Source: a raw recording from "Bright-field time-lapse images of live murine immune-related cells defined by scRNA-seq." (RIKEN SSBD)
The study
The depositors filmed single live mouse cells without labels, then isolated each with an automated cell picker and profiled it by single-cell RNA sequencing, which gave its type. One set covers three cell lines (T cell, leukemia, hematopoietic progenitor); the other covers primary peripheral blood mononuclear cells (CD4+ T, CD8+ T and B cells).

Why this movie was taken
It is one of many single-cell recordings pairing bright-field images with a sequencing-defined type; it was not chosen for any event. This cell was typed as a primary blood B cell. Greyscale transmitted light, one focal plane, Nikon Ti2-E inverted microscope, 20x objective; brightness is optical contrast and depends on focus, not a reporter. 30 frames, 1 min apart, 0 to 29 min. The field is a 32 x 32 µm crop, enlarged 4x (bicubic) from 100 x 100 to 400 x 400 pixels (0.08 µm per pixel as shown), with fixed contrast. The crop appears to be re-centred on the cell in each frame (inferred), so travel across the dish cannot be read. No treatment, stimulus or control is recorded; medium, temperature and substrate are unknown.

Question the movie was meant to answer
What do this cell's outline, size and internal contrast look like over 29 min, and do they change?

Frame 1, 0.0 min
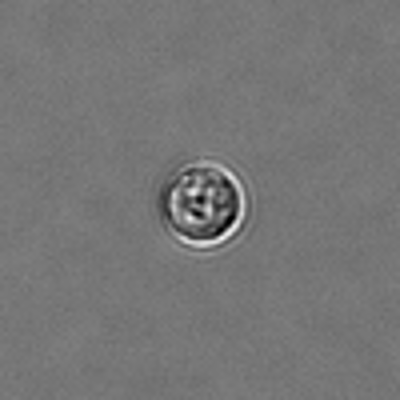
The cell is a primary mouse B cell from blood, typed afterwards by its RNA. Most blood B cells are resting: a nucleus of largely condensed chromatin fills most of the cell, wrapped in a thin shell of cytoplasm holding a few mitochondria and little secretory membrane. Beneath the plasma membrane, cortical actin tied to the membrane by ERM proteins keeps the cell round and bears its short microvilli. In other work, B cells that meet antigen or chemokine loosen this cortex, spread or polarise, and crawl with a leading edge and a trailing uropod. No stimulus is recorded here, so the movie probes what the cell does at baseline over half an hour.

At the start the cell is rounded and unpolarised. Its outline is smooth and nearly circular, about 6 to 6.5 µm across, the size expected of a small resting lymphocyte, with no lamellipodium, uropod or bleb. The sharp, unbroken edge suggests an intact membrane, though it does not prove viability. The coarse internal mottling probably comes from chromatin clumps overlaid by organelles; without a label, and with contrast this dependent on focus, I cannot assign the two darkest central spots to nucleoli, heterochromatin or mitochondria.

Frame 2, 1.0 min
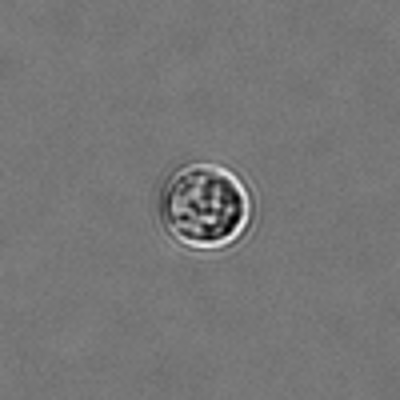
The B cell holds its round, unpolarised shape while the pattern inside it is largely replaced within a minute. The outline stays smooth and close to its starting size, with no protrusion, so the cortex shows no sign of loosening or pushing outward. Inside, the two compact central dark spots give way to several smaller ones spread across the cell, including one near the margin.

Chromatin is an unlikely source of so complete a change: in other interphase cells, its domains mostly jiggle by a fraction of a micron over a minute. Mitochondria and vesicles moving along microtubules can travel micrometres in that time, and could redraw part of the pattern. A loosely attached, round cell can also roll, bringing other organelles into the focal plane with little change in outline. I favour rolling or organelle movement, but a small focus shift could look similar, and two frames cannot separate them. The central spots therefore cannot be treated as fixed landmarks.

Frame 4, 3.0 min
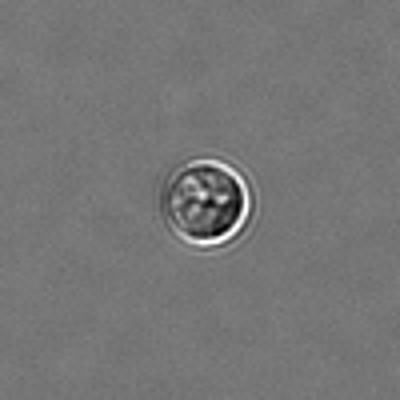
The B cell stays round and unpolarised while its interior is redrawn twice more. The pattern at 2 min, a broken dark network around a paler centre, gives way by 3 min to one central dark patch flanked by pale spots. I can follow no feature securely from one minute to the next, so the first change was not a one-off.

The cell can turn, but it is not tumbling freely. An unattached sphere this size should turn by tens of degrees a minute through thermal motion, and the same motion should carry it roughly 2 µm along each axis every minute, even slowed by the dish. Against the faint fixed background texture, this cell moves only about half a micron in the first two minutes, then just under 2 µm by 3 min. It is therefore probably held loosely, free at most to rock or pivot, and organelle movement may matter more than rolling. The stronger, more lopsided edge contrast and softer interior at 3 min suggest that a change in focus or cell height also contributes. The constant size and smooth outline show no spreading, swelling or blebbing, consistent with an intact, restraining cortex.

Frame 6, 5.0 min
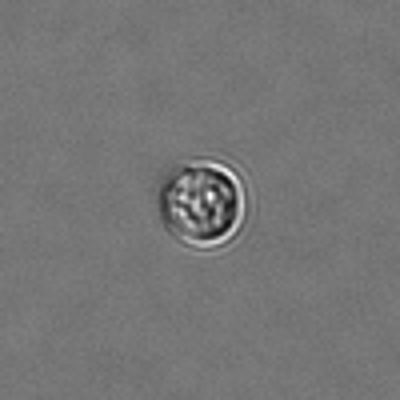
The B cell begins to travel, and its margin shows the first slight departure from a smooth circle. Against the fixed background it moves about 2 µm from 3 to 4 min and 2.6 µm from 4 to 5 min, toward its strong-rimmed side. The edge is faintly angular at 4 min. By 5 min the side that trails has a flattened facet between two low corners, with a dark border where the bright rim has faded. A crawling lymphocyte narrows and retracts its rear, so this could be the start of polarity; a cell carried by the medium and dragging on a point of attachment would also deform at the back. The same rim was already weaker at 3 min, so tilt or defocus could exaggerate the shape. Nothing extends far enough to call a lamellipodium, uropod or bleb.

Inside, a central dark patch and neighbouring pale spots persist from 3 to 4 min, then give way to a finer, winding network by 5 min. That pace fits a cell that slid or turned little in one minute and rolled in the next, although the sharper texture suggests focus also shifted. If the facet later moves around the margin, rotation would gain support.

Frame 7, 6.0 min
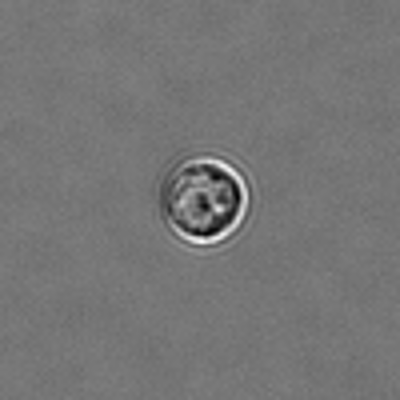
The B cell makes its fastest move yet, about 5.5 µm in one minute in nearly the same direction, while returning to a nearly smooth, round outline of unchanged size. The pace is in the range of naive B cells crawling in follicles, which average about 8 µm a minute (PMC9627044), but those cells crawl on stroma under chemokine and this one shows no leading edge or uropod. A loosely held cell rolled along by flow in the medium fits the round shape at least as well.

The facet and its two low corners lasted no more than a minute or two. A shallow bulge or retracting rear could be drawn back that fast: in other cells, cortical actin turns over in tens of seconds and myosin restores tension. Rolling could equally have carried it out of profile. It does not clearly reappear elsewhere on the margin, so the rotation test I proposed remains unanswered.

The interior is redrawn again, from the winding network to a compact dark centre beside a pale spot. Rolling 5.5 µm without slipping would turn a cell this size by about 100 degrees, enough to replace the whole face. The rim remains weakest on the same side throughout, so that asymmetry is probably optical rather than a patch of cortex turning with the cell.

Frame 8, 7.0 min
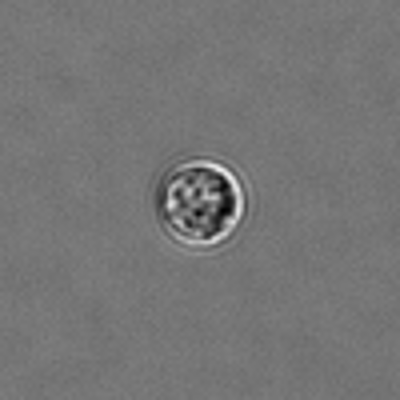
The B cell travels almost 5 µm further along the same line while staying round and the same size, with no return of the low corners seen at 5 min. Moving this far as an unpolarised sphere, with no front or tail, favours being rolled or carried over active crawling. The rim remains weakest on the same side while the interior is redrawn, further support for an optical cause.

Inside, the broad even area gives way to several separate dark spots, each well under a micron across, among pale patches. A pale spot now sits against the leading margin, on the side where one lay nearer the centre at 6 min. If it is the same body, a forward roll of roughly 30 to 40 degrees would carry it there, less than the 90 degrees expected for rolling without slip, so the cell would have had to slide as well. However, a compact dark spot remains near the centre, and a rigid roll should shift that too unless it lies deep, near the axis. Independent organelle movement therefore stays possible, as does a focal shift exposing a different layer. The scattered spots could be mitochondria, vesicles or chromatin clumps; their sudden appearance does not show that new granules formed.

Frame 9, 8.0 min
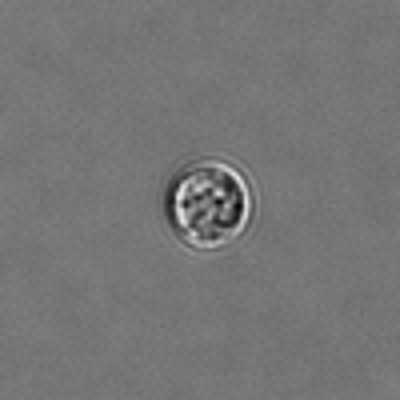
The B cell slows but is still travelling, about 3 µm in this minute, which brings its run since 3 min to about 17.5 µm, almost straight. It remains an unpolarised sphere of the same size while its interior is reshuffled once more. Several separate dark spots give way to a short row of spots across the middle and, to one side, a curved dark band about 2 µm long that partly encloses a paler area. The band could be a mitochondrion, or nuclear edge and cytoplasm seen in a new orientation, but spots and strands this close to the resolution limit can also merge through small focus changes.

The pale marginal body from 7 min cannot be followed securely. A pale spot now sits farther around the same margin, but turning the other features with it does not reproduce the new pattern. Simple in-plane rotation is therefore unlikely, leaving rolling out of plane as the cell moves, organelle movement or refocusing. On the trailing side, where the rim is weak, a dark crescent now borders a bright inner arc, the reverse of the opposite edge; this persistent shading favours optics over a membrane fold, and the cortex shows no protrusion.

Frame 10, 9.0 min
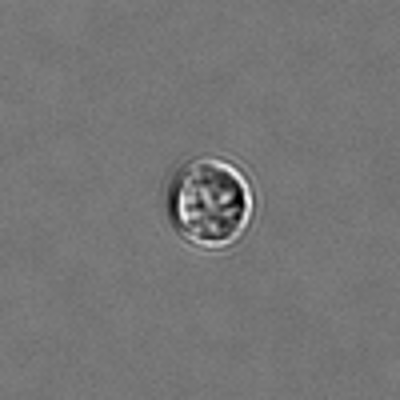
The B cell's run ends: it moves only about 1 µm in this minute, after 3 to 5.5 µm in each of the previous three. It remains rounded and unpolarised, so stopping brought no spreading or flattening onto the dish. A cell that had been rolling may have caught on the surface, or whatever carried it may have died away; nothing here separates these.

Although the cell has almost stopped, its interior changes again. The curved dark band breaks up, and a slanted pale bar about 2 µm long now crosses the middle among shorter pale streaks. A dark patch near the strong-rimmed margin looks similar to one at 8 min, but the match is no better than chance and I would not track it. Rolling along the dish cannot account for this minute's change, which leaves rocking in place, organelle movement or refocusing. The pale bars have the size of mitochondria, but could equally be gaps between chromatin clumps, since focus can reverse contrast.

The outline looks slightly flattened where the rim fades, but the opposed edge shading has also strengthened, so I would not read this as cortical yielding.

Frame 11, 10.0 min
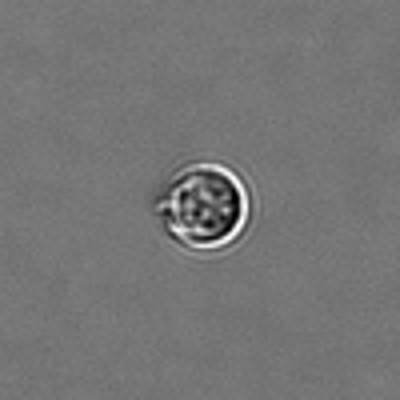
The B cell now shows its first clear projection, a knob reaching about 1 µm beyond the body, on the side that trailed during the earlier run. The body itself shifts about 1.5 µm away from the knob in this minute. The margin runs in straighter flanks toward the knob's base, with a low corner beside it, while the opposite edge stays evenly round. That local reshaping suggests the cell's own cortex has given way, pushed outward or been pulled, more than a particle settling against it.

A bleb, where membrane detaches from weakened cortex and cytosolic pressure inflates it, can form in seconds. However, this knob is uneven and part dark, so an actin-driven ruffle, a small uropod-like tail or a strand stretched from a point of attachment fits equally well. It would hold only about 1% of the cell's volume, so the unchanged body size is no argument against it. Turning could also have brought an existing projection into profile, or a vesicle or debris may have stuck there.

The weak rim on this side is probably optical, but the knob is not, and it lies on the same side as the 5 min facet. The interior is rearranged again, but one knob does not establish polarity or motility.

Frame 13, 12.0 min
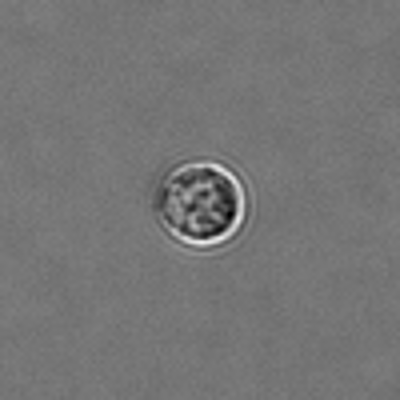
The B cell has lost its projection within one minute and returned to a rounded, unpolarised shape of unchanged size. By 11 min the knob, straight flanks and low corner have all gone, leaving only a weak rim there. Retraction fits: in other cells, actin and ERM proteins rebuild a cortex beneath a bleb's membrane and myosin pulls it in over a minute or so, and a small ruffle can collapse as fast. Turning out of profile would hide the knob too. Shed debris is less likely, since no free particle appears nearby, though it could have left the focal plane.

At 12 min a short dark crescent marks the margin on the same side, perhaps a low bulge or the knob seen obliquely, but equally the shading that side has carried all along. The cell now hovers within a micron or two of where its run ended, far less than a free sphere would drift, so it is probably held to the dish and not tumbling freely. If the 5 and 10 min features share one patch of cortex, that patch has kept facing the same way, which fits a tethered cell. The interior again changes each minute without travel, which favours rocking on the tether, organelle movement or refocusing.

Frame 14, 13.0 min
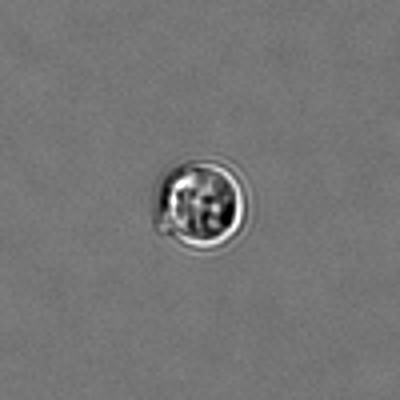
The B cell reshapes the same side again, more extensively than at 12 min. The short dark crescent there now runs about 4 µm around the margin, backed by a bright inner arc, and a knob a little under 1 µm across sits at its end. The rest of the outline stays round and the cell's overall size barely changes.

A low cap of cytoplasm, with the inner arc marking its boundary with the denser body, would fit, as would a ruffle seen partly edge-on. The knob could be a small bleb or the ruffle's folded end. Its return makes a locally active or weak patch of cortex more likely, and further counts against free tumbling. If so, the cell may be weakly and intermittently polarised, though no spreading or uropod is visible.

A dark patch opposite has also deepened, probably from the darker spot there at 12 min. This opposed shading may reflect tilt or focus, so the crescent's thickness is not a measure of cytoplasm.

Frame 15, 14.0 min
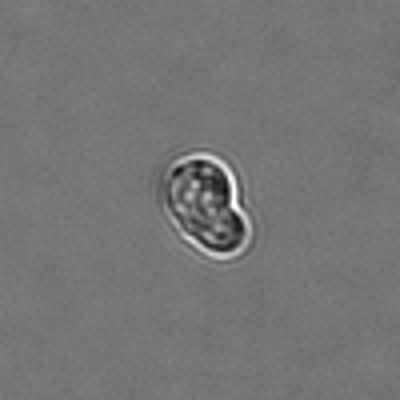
The B cell has broken its round symmetry, elongating within a minute into a two-lobed body about 8 µm long, with a sharp notch on one flank and an almost straight opposite flank. The smaller lobe is too broad, and its granular interior too continuous with the body, for a mere ruffle, and no separate cell was nearby to dock. Projected area rises by about 17%, as expected when a sphere elongates at constant volume; treating the body as round in section gives a volume within the range of the round frames, so contents have probably been redistributed without swelling.

The larger lobe stays within about half a micron of where the cell was, so the smaller lobe has pushed out from a body that did not travel. In other lymphocytes, weakening of the cortex on one side and myosin contraction elsewhere drive such polarisation, and the nucleus deforms with it. The notch could be a contractile constriction. A large bleb is also possible, though a fresh one usually looks clear. Division is unlikely, with no visible mitotic figure and only one flank indented.

The lobe lies well away from the 13 min knob and crescent, and points within about 25 degrees of the cell's earlier run. That leans toward a front reaching out opposite a weak rear, but one frame cannot distinguish it from a uropod.

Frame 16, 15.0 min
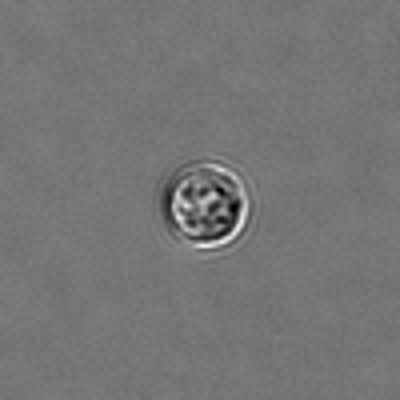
The B cell has rounded up again within a minute. Its smaller lobe and notch are gone, leaving one nearly circular body about 6.5 µm across with no uropod or lamellipodium. The two-lobed shape was therefore a brief excursion, not stable polarity or division, and it carried the cell less than a micron.

Cortical tension, from actin with myosin pulling on it, probably drew the lobe back. In other leukocytes, this tension rounds a deformed cell in tens of seconds to about a minute. Projected area falls back to its earlier value, as it should when an elongated body of constant volume rounds up, so contents were redistributed, not lost. An elongated cell turned end-on could also look round, but should then appear nearer 5 µm wide, unless it had been flattened. The coarse dark spots inside cannot be matched to those at 14 min, as expected after such a large deformation.

A dark crescent and bright inner arc return on the same side as at 8 and 13 min. Their reappearance after this reshaping makes me doubt my cytoplasmic cap at 13 min; fixed optical shading explains them more simply.

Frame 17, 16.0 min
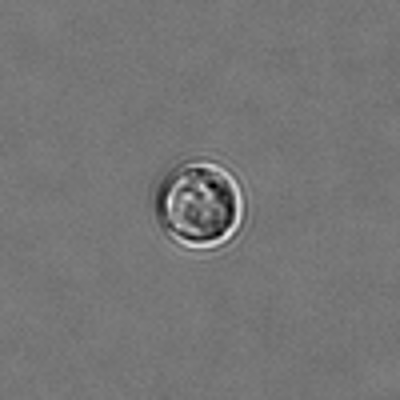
The B cell holds its recovered round shape for a second minute and stays in place, so the rounding at 15 min was not just a pause in ongoing elongation. It shows no lobe, notch or knob, and its diameter stays near 6.5 µm. The cortex probably again carries fairly even tension around the cell; nothing suggests swelling or lasting polarity after the deformation.

Inside, most of the coarse dark spots give way to softer mottling. A compact dark spot toward the strong-rimmed side lies less than half a micron from one at 15 min, but the rest of the pattern matches no better than unrelated minutes do, so it may be a different body. A dark zone near that margin now forms a longer band beneath the bright rim and may be partly optical. A small rocking turn, organelle movement or refocusing could each produce this. The stronger, more complete rim beside a fainter interior suggests a focus or height change contributes, so the loss of spots does not show that organelles or chromatin dispersed.

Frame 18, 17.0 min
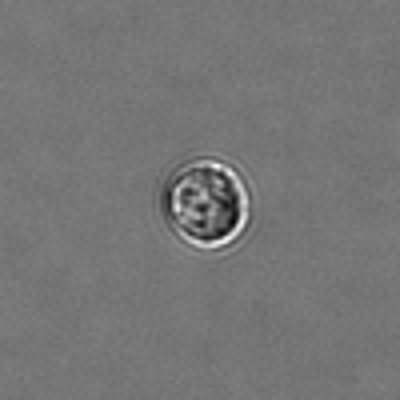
The B cell stays compact and unpolarised, but its outline departs slightly from a circle, measuring roughly 6.8 by 6.3 µm with straighter stretches between gently rounded shoulders. That is far milder than the two-lobed excursion. Slightly uneven cortical tension could cause it, as could a small turn of a not-quite-spherical cell; one faint oval is not renewed elongation.

Inside, the compact dark spot seen at 16 min is gone. Pale spots and an oblique dark band replace it, and separate dark spots, each under a micron, appear in the weak-rimmed half. Organelle movement, turning or refocusing could all do this. The dark zone along the strong-rimmed margin remains through this reshuffling, so it is probably largely optical. The opposite crescent has shortened and narrowed, with no protrusion left behind.

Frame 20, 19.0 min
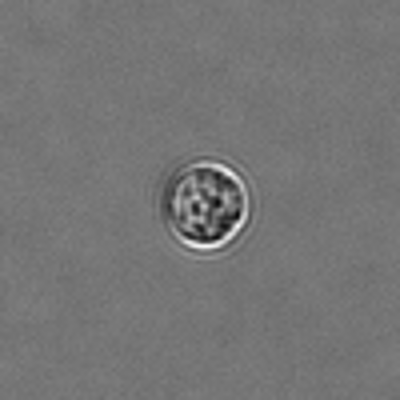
The B cell evens out its slightly angular outline by 18 min, and at 19 min remains compact and unpolarised at about the same size. The mild oval at 17 min therefore did not lead to renewed elongation. A straighter stretch, roughly 2 to 3 µm long, now appears on the strong-rimmed side. Uneven cortical tension or a turn of an imperfect sphere could produce it, but it is seen in only one frame.

Inside, the pattern breaks into fine mottling by 18 min, then into two compact dark spots near the centre and a patchy cluster at the flatter margin. Some peripheral patches look alike at 18 and 19 min, but not closely enough to count as the same structures. The dark zone beneath the strong rim has broken into separate patches while the rim stays bright, so my reading of it as largely optical at 17 min went too far; cell contents probably contribute.

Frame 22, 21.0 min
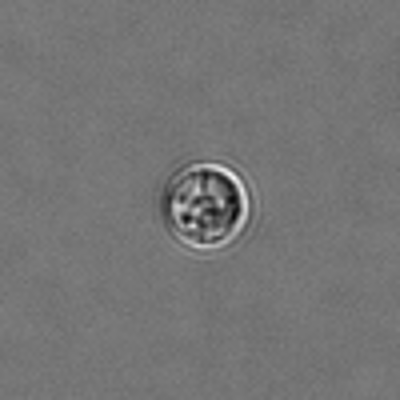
The B cell rounds out again by 20 min and stays compact and unpolarised at 21 min, about 6.5 µm across. The straighter stretch seen at 19 min is gone within a minute, leaving at most a faint flattening at 21 min. Seven minutes after the two-lobed excursion, there is still no second one. A cortex under fairly even tension fits, with any small irregularity evened out or turned out of view.

Inside, the two central dark spots are replaced at 20 min by winding strands, and at 21 min by a curled dark band with a compact spot off to one side. Meanwhile the dark patches shift around the strong-rimmed margin, separate at 20 min and merged into an arc by 21 min. In-plane turning could carry them round, but the central features do not turn with them. Tumbling out of plane, organelle movement or refocusing remain possible. The merged arc again follows the brightest rim, so optics and cell contents probably both shape it.

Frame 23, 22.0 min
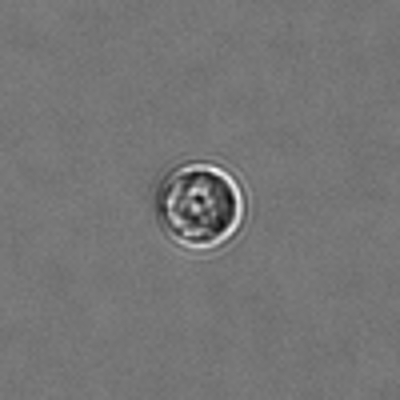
The B cell stays a compact, unpolarised sphere about 6.5 µm across, with no lobe, knob or notch, so the cortex still appears to carry nearly even tension. Any flattening of the margin is too slight to count as a shape change.

Inside, the curled dark band and the compact spot off to one side are gone. A compact dark spot, about half a micron across, now lies near the centre against a similar-sized pale one. Opposed shading of a single tilted body should follow the light-dark direction seen at the cell's edges, but this pair lies roughly across it. Two neighbouring structures are therefore more likely, perhaps a vesicle or mitochondrion beside a chromatin clump. The dark spot could be the off-centre one from 21 min, carried about 1.5 µm by rolling or transport, or a different body brought into focus.

The dark arc beneath the strong rim persists while the centre is redrawn, consistent with the mixed origin I proposed.

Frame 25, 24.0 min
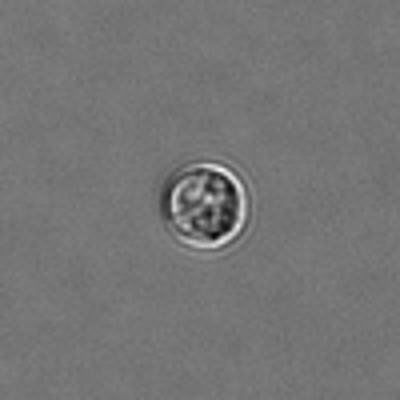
The B cell stays compact and unpolarised at about 6.5 µm. It shifts just under 2 µm toward its weak-rimmed side in the last minute, within the small wandering it has kept up since its run ended, so it still behaves like a cell held near one spot. The dark margin on that side, modest at 22 and 23 min, is somewhat stronger at 24 min, a crescent roughly 3 µm long backed by a bright inner arc. Nothing projects beyond the rounded outline. Opposite edges remain oppositely shaded, as they have throughout, so tilt or refocusing explains the crescent more simply than a cap of cytoplasm, though a shallow cortical bulge is not excluded.

The dark-pale pair at 22 min does not survive the next minute. A pale central spot and a pale streak toward the crescent look alike at 23 and 24 min, but the patterns as a whole match no better than unrelated minutes do, so I cannot use them to judge how far the cell turned. Rocking, organelle movement and refocusing all remain open.

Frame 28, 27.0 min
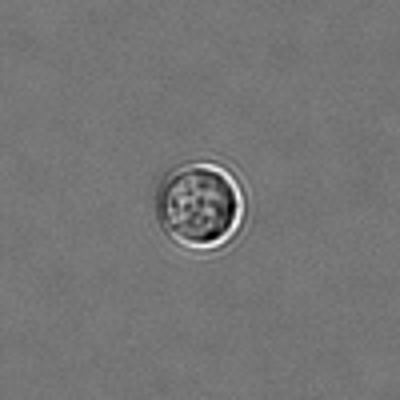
The B cell keeps a round, unpolarised shape about 6.5 µm across and, after moving back by about 2 µm at 25 min, stays within half a micron a minute, so it is held in place and its cortex still restrains it evenly. Thirteen minutes after the two-lobed excursion, nothing has followed it.

The dark crescent on the weak-rimmed side is faint at 25 min, a little stronger but shorter at 26 min, and faint again at 27 min, without any matching change in outline. A small shift in focus or cell height could do this more simply than a cortical bulge.

Inside, pale bodies and a bright spot near the centre give way to finer dark spots, the texture growing gradually finer from 25 to 27 min while its contrast falls to the lowest of the movie. That fading suggests focus or height contributes, so the half-micron dark spots at 27 min need not be new or newly moved. No feature can be followed across these minutes, so organelle movement or rocking probably contributes too. The dark material under the strong rim persists but concentrates into two patches, consistent with its mixed origin.

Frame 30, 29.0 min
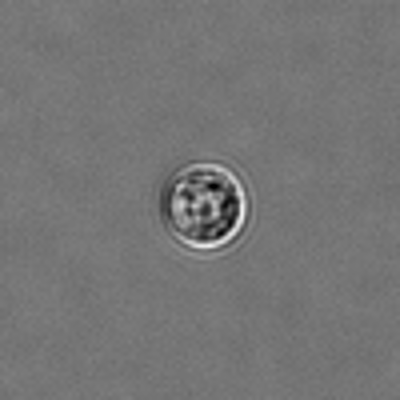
The B cell ends the movie as it began in shape, round, unpolarised and about 6.5 µm across, but about 17 µm from where it started, nearly all of it covered between 3 and 8 min. The two-lobed excursion at 14 min was an isolated, fully reversed event. The outline, at most faintly angular at 28 min, is smooth again at 29 min. A cortex that mostly holds even tension, but can yield and recover within a minute, would explain this, although actin and myosin were not seen.

Inside, contrast recovers at 28 min as a fine winding dark band beside a pale-dark pair, which gives way at 29 min to coarser, separate dark patches and a central spot in a paler surround. The off-centre dark body could have moved about 1 µm, by rocking or transport, but its identity is not secure. Contrast stays high for both minutes while the pattern is replaced, so loss of focus cannot be the whole explanation.

Without labels or focal stacks, the cause of the minute-by-minute interior changes stays unresolved; nothing shows sustained activation, swelling, division or death.

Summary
A resting B cell's cortex, actin tied to the membrane and tensioned by myosin, is known to hold the cell round around a large nucleus and a thin shell of cytoplasm. This cell behaved that way for most of the movie, staying round, unpolarised and about 6.5 µm across. It did not stay in place: against the fixed background texture it barely moved at first, ran about 17.5 µm almost straight from 3 to 8 min, fastest at 5.5 µm a minute, then hovered within a micron or two for the last 21 min. Its margin became briefly faceted at 5 min, on the trailing side, put out a knob of about 1 µm at 10 min that was gone by 11 min, and showed a smaller knob at 13 min. At 14 min the cell became a notched, two-lobed body about 8 µm long, and by 15 min it was round again. Only mild flattening followed, at 17 and 19 min, and the cell was smooth at 29 min. Probably the cortex yielded locally and then recovered its tension, though no actin or myosin was seen. The internal pattern changed almost every minute, through some unresolved mix of organelle movement, rocking or rolling, and focus.

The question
The movie answers clearly for outline and size, but only partly for internal contrast. The outline is nearly circular at 0, 7 and 29 min and changes briefly: a facet at 5 min, knobs at 10 and 13 min, two lobes at 14 min, a straighter stretch at 19 min. Diameter stays near 6.5 µm in the round frames, with no sustained swelling or shrinkage. At 14 min the projected area rises about 17%, as elongation at constant volume should produce; volume itself was only estimated. Internal contrast is coarse mottling in which successive minutes match no better than unrelated ones, with 3 to 4 min the one clear exception. Its change is clear, its cause is not. One cell cannot show what is typical, but in two other B cells of the same set the interior is also redrawn within a minute and brief knobs or points come and go, repeatedly in one of them.

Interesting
1. The larger shape changes cluster between 10 and 14 min, just after the run ended. This could be a short spell of weak or contractile cortex, or an abortive attempt to polarise: the 14 min lobe points roughly along the earlier run, while the body stays put. I am confident of the shapes, but not of the mechanism. Imaging every few seconds with labelled actin and membrane, with and without a myosin inhibitor, would separate bleb, ruffle and constriction.

2. The run was at a speed within reach of crawling B cells, which average about 8 µm a minute in follicles (PMC9627044), but the cell stayed round and showed no front. Being rolled by the medium fits as well; movement of the stage is less likely but not excluded. Tracking neighbouring cells and beads in the same field would decide.

3. The interior rearranges within a minute even when the cell barely moves, and it does so too in the two other B cells, which hardly left their spots, one of them with a steady rim. Free tumbling and focus drift are therefore unlikely to be the whole cause; organelle movement or rocking on a tether is more likely. Fast focal stacks with labelled DNA and mitochondria would show whether everything turns together.

4. The facet and both knobs arose on the weak-rimmed side. The weak rim itself is probably optical: its direction stayed roughly the same while this cell travelled and deformed, and each of the other two B cells has its own fixed direction, while one of them puts out knobs on several sides. The clustering of this cell's knobs could reflect a tethered rear, but three events are too few to say.

